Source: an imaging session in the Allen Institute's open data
# Motor cortex waits for a reward that it barely controls

On paper, this mouse was good at its first session with a brain-computer interface. One neuron in its motor cortex had been coupled to a movable water spout, and the spout delivered water on 110 of 130 trials. But that neuron became quieter when the task began, and most of the spout's movement was set off by flicker in the measurement of its brightness.

The accident makes the session informative. Water crept toward the mouse at an irregular pace that the animal did little to set, so the nearness of reward and the passage of time came partly apart. One group of cells grew more active as the spout approached and shut down once water arrived. Others took over during and after drinking. The circuit had a well-ordered pattern for collecting a reward, and the one neuron meant to earn it had little part in that pattern.

## The circuit and the experiment

Layer 2/3 of motor cortex is a network of interconnected excitatory neurons that combines sensory and frontal input and passes the result to the deeper output layers. In the interface task, the experimenter picks one of these cells, the conditioned neuron, and lets its activity drive the spout. In published work with this method, mice raised that neuron's activity about 2.2-fold within 40 trials, while most surrounding cells changed little (Daie and colleagues, bioRxiv, 2026).

Here a head-fixed female mouse, five and a half months old, carried the calcium indicator jGCaMP8s in excitatory neurons. A two-photon microscope imaged primary motor cortex 150 micrometres below the surface, 58 times a second. Each trial began with the spout withdrawing and a tone sounding. The spout stepped forward when the conditioned neuron was brighter than a threshold, and faster the brighter it was. If it covered the distance, 13 steps, within ten seconds, the next lick released water. The tongue could reach it two or three steps earlier, but those licks were dry. The next tone came about 3.6 seconds after the water.

The mouse worked through two blocks, of 58 and 72 trials, with about two minutes of rest recorded before and after. Nineteen cells, including the conditioned neuron, were followed throughout. The wider population of 151 cells was measured in the second block. Activity is given as the percentage rise of fluorescence above a cell's quiet level, and a burst means a rise of at least 50%. Timing relative to behaviour is good to about a tenth of a second.

## 1. The conditioned neuron's bursts were not needed for most rewards

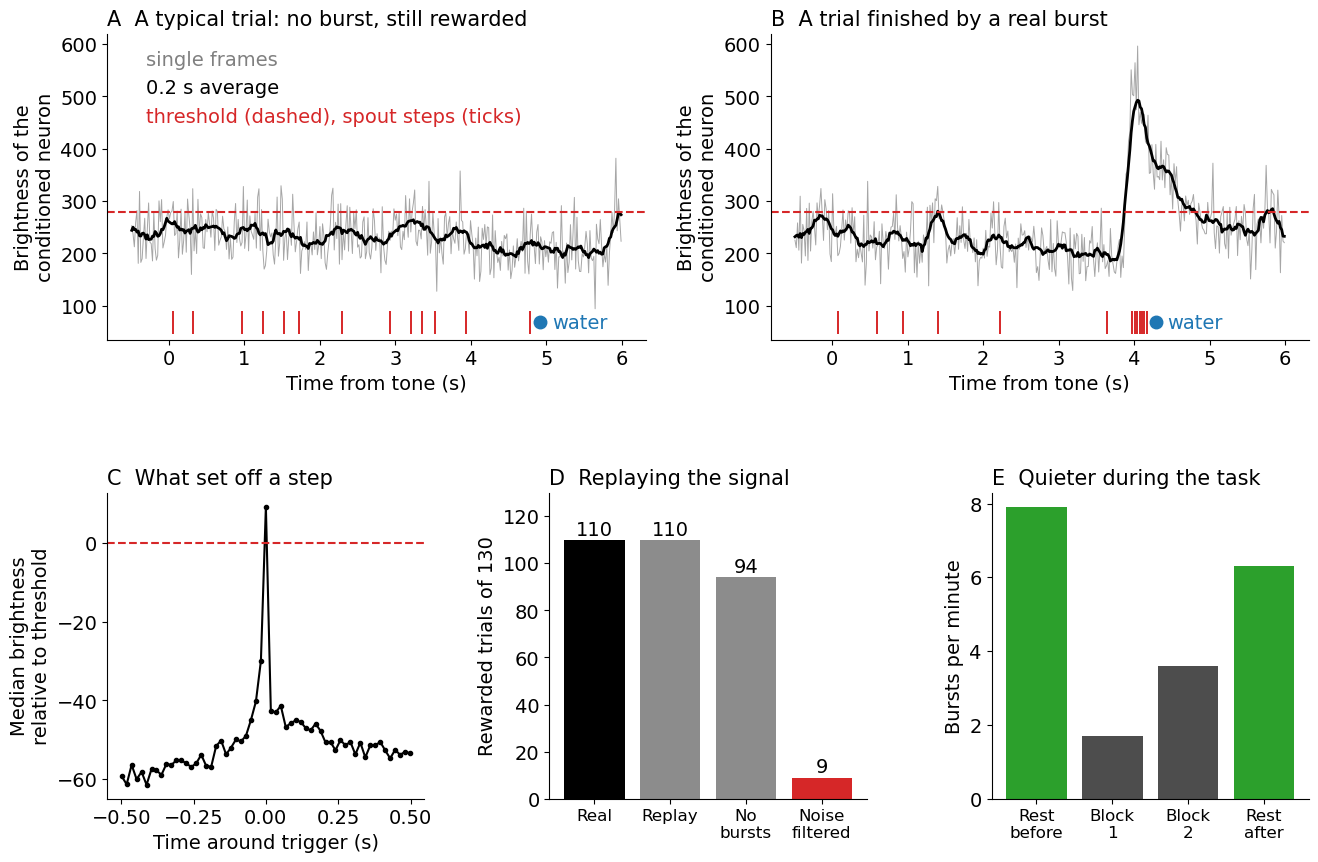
A real burst in the conditioned neuron lasted about 0.4 seconds at half height and could sweep the spout in at once (panel B). Most trials looked like panel A instead. The cell's average brightness stayed below threshold, yet the spout advanced, because single frames scattered above the line. The typical step followed a blip only one or two frames long, far too brief to be a calcium signal (panel C). For 85% of about 1,600 steps, the brightness just before and after the blip averaged below threshold. Of the 110 rewarded trials, 71 contained no burst.

A simple model of the spout, tuned to this session and fed the recorded signal, reproduces the 110 rewards and the lengths of individual trials (correlation 0.93). With every burst removed, it still delivers about 94 rewards. With the bursts kept but the flicker averaged over a tenth of a second, it delivers 9 (panel D). Stretches of signal taken at random from within 15 seconds of each trial earn 107, so the cell gained little from knowing when a trial was on.

The cell was not irrelevant. Its low-level glow, which includes small calcium events and light from surrounding tissue, set how often the flicker reached threshold. Flicker added to its usual level earns about 81 rewards in the model, and flicker added to its quietest level only about 32.

The likely cause is the photon noise of very short exposures, passed to a controller that reacts to single frames. For the brain, the consequence is a weak teaching signal. Learning by reinforcement needs outcomes to differ according to what a neuron does, and here water usually came either way.

## 2. The conditioned neuron quietened when the task began

The conditioned neuron burst 7.9 times a minute during the opening rest. It dropped to 1.7 a minute in the first block, ran at 3.6 in the second, and reached 6.3 at rest afterwards (panel E above). A cell chosen for being active will tend to look quieter later by chance, and this field slowly dimmed, but neither effect explains the recovery. The rest periods were short, holding only 14 and 13 bursts in a few clusters, so the closing rate could be either a return to rest or a continuation of the rise between blocks.

There is little sign that the cell learned to burst on cue. Of its 57 bursts during the task, 72% fell while the spout could be moved, and such periods made up about 64% of the time anyway. The large changes in performance followed the experimenter's settings. The spout's median travel time was 7.2 seconds at first, under 3 seconds when the thresholds were eased, and 5.6 seconds when the task was made harder again after trial 15 of the second block. Within each of the two long stretches at fixed settings, trials did not get faster, though the dimming image was working against the mouse.

The doubling of bursts between blocks points the other way. After the task was made harder, the cell's burst rate climbed for several minutes, reaching 13 bursts in one two-minute stretch, as many as at rest. That could be the start of learning. It did not last, and the final minute or so held only two bursts.

A plausible guess is that this neuron receives less excitation, or more inhibition, when the mouse is attending to the spout. If so, the task asked the animal to raise a cell that engagement itself turns down.

## 3. The surrounding cells were organised around the water

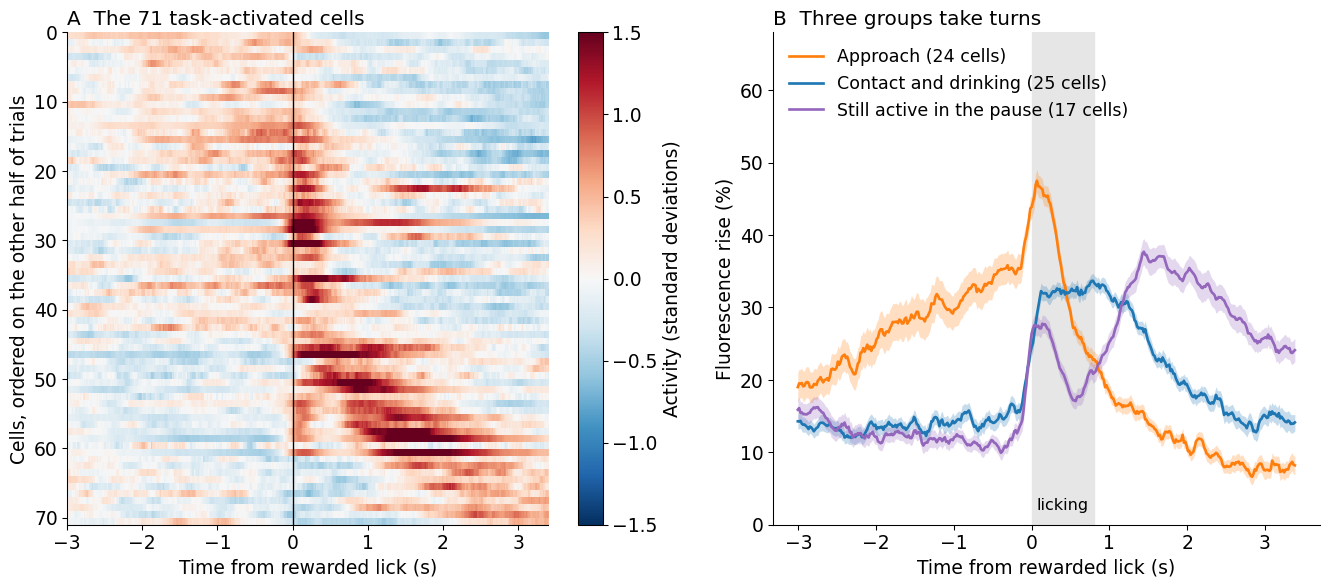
Of the 151 cells, 71 (47%) were reliably activated in some part of the trial. Another 35 (23%) only dipped below their average. These counts include only effects that hold whether or not light from the neuropil, the surrounding mesh of axons and dendrites, is subtracted.

The start of a trial activated few cells, 7 to 18 depending on how they are counted. The final approach of the spout activated 24, and the first 0.6 seconds after the rewarded lick activated 47, nearly a third of the population. Twenty-three were active from then until two seconds, and 17 in the remaining pause before the next tone. Many cells spanned neighbouring periods. Their order was repeatable: peak times on one half of the trials predicted those on the other half with a rank correlation of 0.79.

Three groups took turns (panel B). Approach cells built up over seconds and peaked at tongue contact. Drinking cells held a plateau through the bout of licking, which lasted about 0.8 seconds at eight licks a second. A third group peaked at 1.4 seconds, after the tongue had usually stopped touching the spout. All three rose at contact, but they then parted sharply, since none of the 24 approach cells was among the 23 activated between 0.6 and two seconds.

This sequence probably reflects the actions of reaching for water, taking it and finishing with it. In other work, neurons that encode licking were most common in motor cortex, and responses to reward independent of licking were rare across the regions sampled (Ottenheimer and colleagues, eLife, 2023).

The other 45 cells (30%) had no dependable relation to the trial. The conditioned neuron was one of them, apart from a brief rise before water that the task itself guarantees. They were not silent, as 36 produced at least one clear calcium event a minute. Most have weak task responses that cannot be separated from the neuropil, and others may follow movements that were not measured.

## 4. Approach cells followed the spout more than the clock

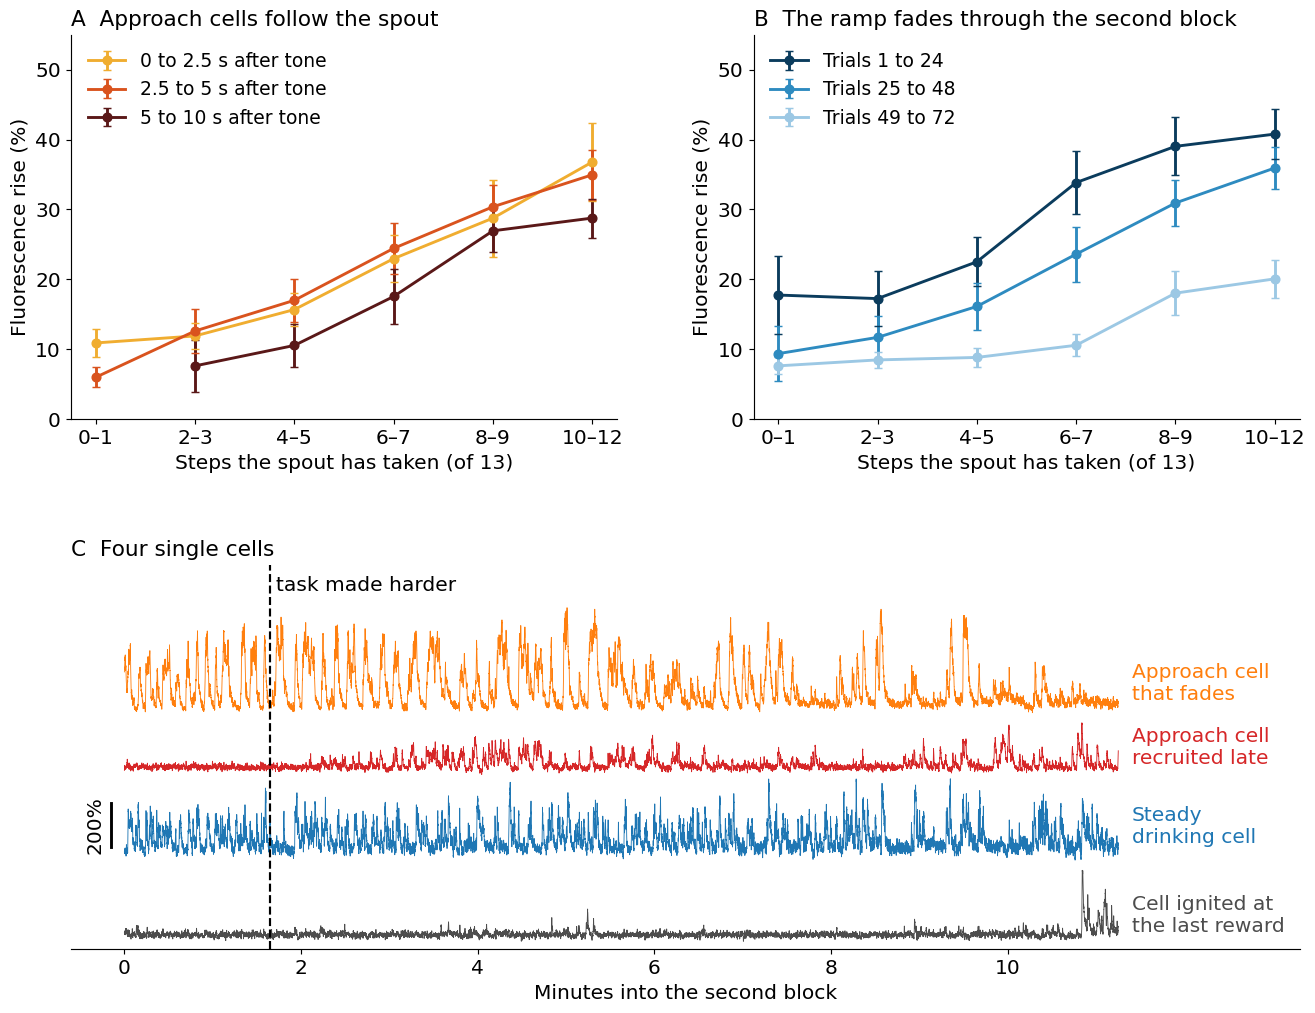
Ramping activity before a timed movement is well known in frontal cortex and striatum, where it is thought to act as an adjustable timer (Yang and colleagues, Nature, 2025). The ramp here could have been such a timer, started by the tone. Because the spout advanced erratically, the same position was reached early on some trials and late on others, which allows a test.

The approach cells mainly followed position (panel A). Their activity rose from about 11% over the first three steps to 30% after ten, before the tongue had touched the spout. A given position produced no more activity seven seconds into a trial than two seconds in. Allowing for a slow decline over the block, each step added 1.9 percentage points (95% interval 1.2 to 2.4), whereas each second of waiting added 0.3, indistinguishable from zero. On trials not used to pick the cells, position explained 14% of the moment-to-moment variation. Elapsed time alone explained 7%, and added almost nothing once position was known. The gain per step was similar, 2.2 points, on the 11 trials that never ended in water.

Time was not wholly absent. In the middle 41 trials of the block, waiting added about 1.6 points a second, although position still explained more, 23% against 15%. Most of the variation remained unexplained by either.

The approach cells did not appear to be moving the spout, because their activity was unrelated to the conditioned neuron's signal (correlation −0.02). They were related to the mouse's eagerness. They reached 45% before rewards that the mouse anticipated with dry licks, and 26% before other rewards. Water switched them off, from 46% at contact to 16% a little over a second later. On the five occasions when a first lick found no water for at least 1.5 seconds, they stayed on, at 54%.

These cells probably turn the sensed nearness of the spout into an attempt to reach it, which persists until it succeeds. In the published apparatus, a pole on the spout lets the whiskers feel its position. The cells could equally be driving whisking, posture or licks that fall short. This session cannot separate an expectation from the movements that express it.

## 5. Anticipation faded while responses to water held

The ramp weakened over the eleven minutes of the second block (panel B above). With the spout six to eleven steps along, approach cells averaged 38% in the first third of the trials, 30% in the middle third and 16% in the last. In the final second before water the fall was milder, from 39% to 28%. The mouse changed in step with them. Dry licks preceded 17 of 24 rewards in the first third and only 3 of 16 in the last. The median delay from the spout's arrival to the rewarded lick grew from 0.11 to 0.25 seconds.

The image dimmed by about 12% over the same period, but failing optics should have weakened all responses. The approach cells still reached about 46% at contact in every third, and the 34 other cells activated by contact or drinking rose slightly, from 29% early to 35% late. The circuit lost much of its activity ahead of the water and kept its reaction to it. Waning thirst is the simplest explanation, though fatigue or discouragement at the slower spout would look similar.

Two striking cells went against the decline (panel C above). One approach cell produced no clear events in the first 99 seconds, while rewards came quickly. It began firing 27 seconds after the task was made harder and produced 60 events within 200 seconds of the change, with almost no shift in its resting brightness. It may be recruited by long waits or extra effort, but several other cells had spells of high activity at unrelated times, so the timing could be chance.

The other cell averaged just 6% for nearly eleven minutes. At the very last reward it leapt above 300%, and it kept firing for the remaining 25 seconds, averaging 64%. The leap coincided with the block's largest surge in the neuropil, so a vigorous movement or a jolt of arousal may have set it off.

## 6. Four cells fired twice for each drink

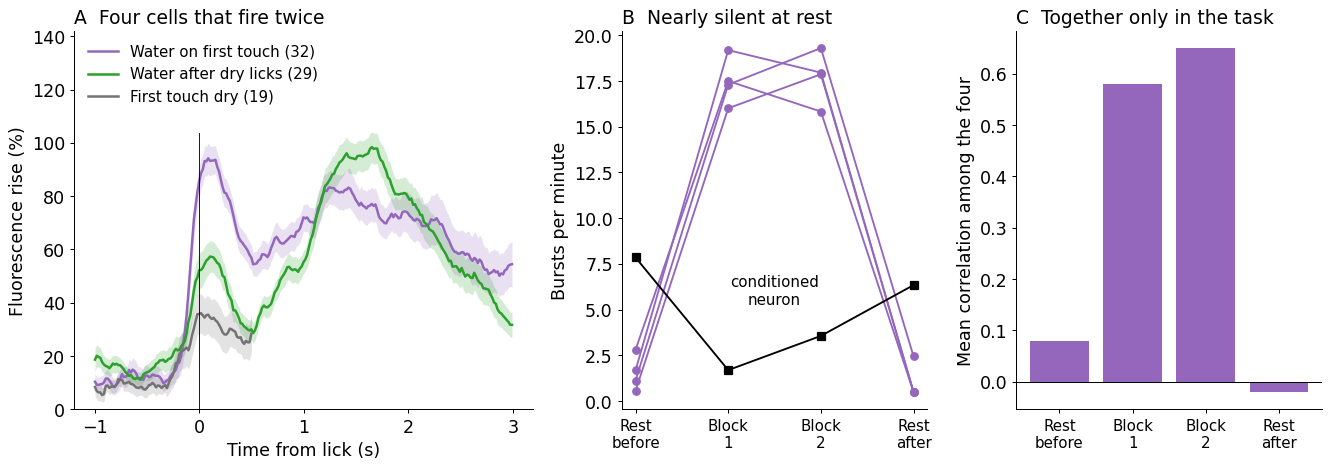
Four strongly active cells shared a distinctive pattern. They peaked 0.1 seconds after the rewarded lick, dipped at 0.5 seconds while the mouse was lapping, and peaked again near 1.4 seconds. Their measurement noise was independent, so they were not pieces of one cell body. Their second peak came while the neuropil was dimming, so it was not stray light.

The first peak depended on how the mouse arrived at the water (panel A). Activity jumped by 76 percentage points when the first touch of the tongue was rewarded, by 38 when dry licks had come first, and by 24 at a first touch that was dry. The first block showed the same order, at 52, 28 and 20. The difference between the two kinds of reward held after allowing for time in the session.

This resembles a signal of surprise, larger for a reward the mouse was not already reaching for. The timing argues against a response to the water itself. The rise was locked to the lick more than to the spout's arrival, and it was steepest about 0.09 seconds before contact, although that lead is at the limit of the timing. A better guess is that the cells accompany an abrupt launch into drinking from stillness.

The second peak looks like a signal that licking has ended, but it failed the direct test. Across 110 rewards, longer bouts of licking did not delay it (rank correlation −0.12), and in the first block the mouse usually resumed licking at about that time. It might accompany swallowing or other mouth movements that need not touch the spout.

## 7. The same four cells were nearly silent at rest

During the task these four cells acted almost as a unit, with average pairwise correlations of 0.58 and 0.65 in the two blocks. A typical pair in the wider population had a correlation near zero. The four also shared their trial-to-trial departures from the average reward response, with correlations of 0.35 to 0.74. They even fired together on trials that brought no water (correlation 0.45).

At rest they nearly stopped. They burst about 18 times a minute during the task, against 1.5 before it and 1.0 after it (panel B above). With neuropil light removed, their correlation was 0.08 in the opening rest and −0.02 in the closing one (panel C above). More than a hundred rewarded activations left no visible tendency to fire together unprompted, though cells this quiet give little chance to detect one in two minutes.

Among all 19 continuously followed cells, the pattern of which pairs fired together was much the same in the two blocks (correlation 0.87). It resembled rest only faintly, at 0.22 before the task and 0.14 after. The two rests resembled each other no better (0.22), so rest showed little repeatable pattern of its own. The simplest guess is that the four share an input tied to movements of the mouth, which the task calls up and rest does not. Whether they also excite one another cannot be told from these correlations.

## What the session suggests

In this one mouse, cells that were almost silent at rest became a coordinated group around each drink, while the conditioned neuron, lively at rest, went the opposite way. Across the 19 cells, bursting at rest was only a loose guide to bursting in the task (rank correlation 0.4).

Daie and colleagues propose that learning works by rerouting preparatory activity, present before a trial begins, toward the cells that control the conditioned neuron. This circuit had cells active in that pause, yet their activity did not predict the conditioned neuron's signal on the next trial (rank correlation 0.08). It is a guess, but a testable one, that the link failed to form because the water came without it.

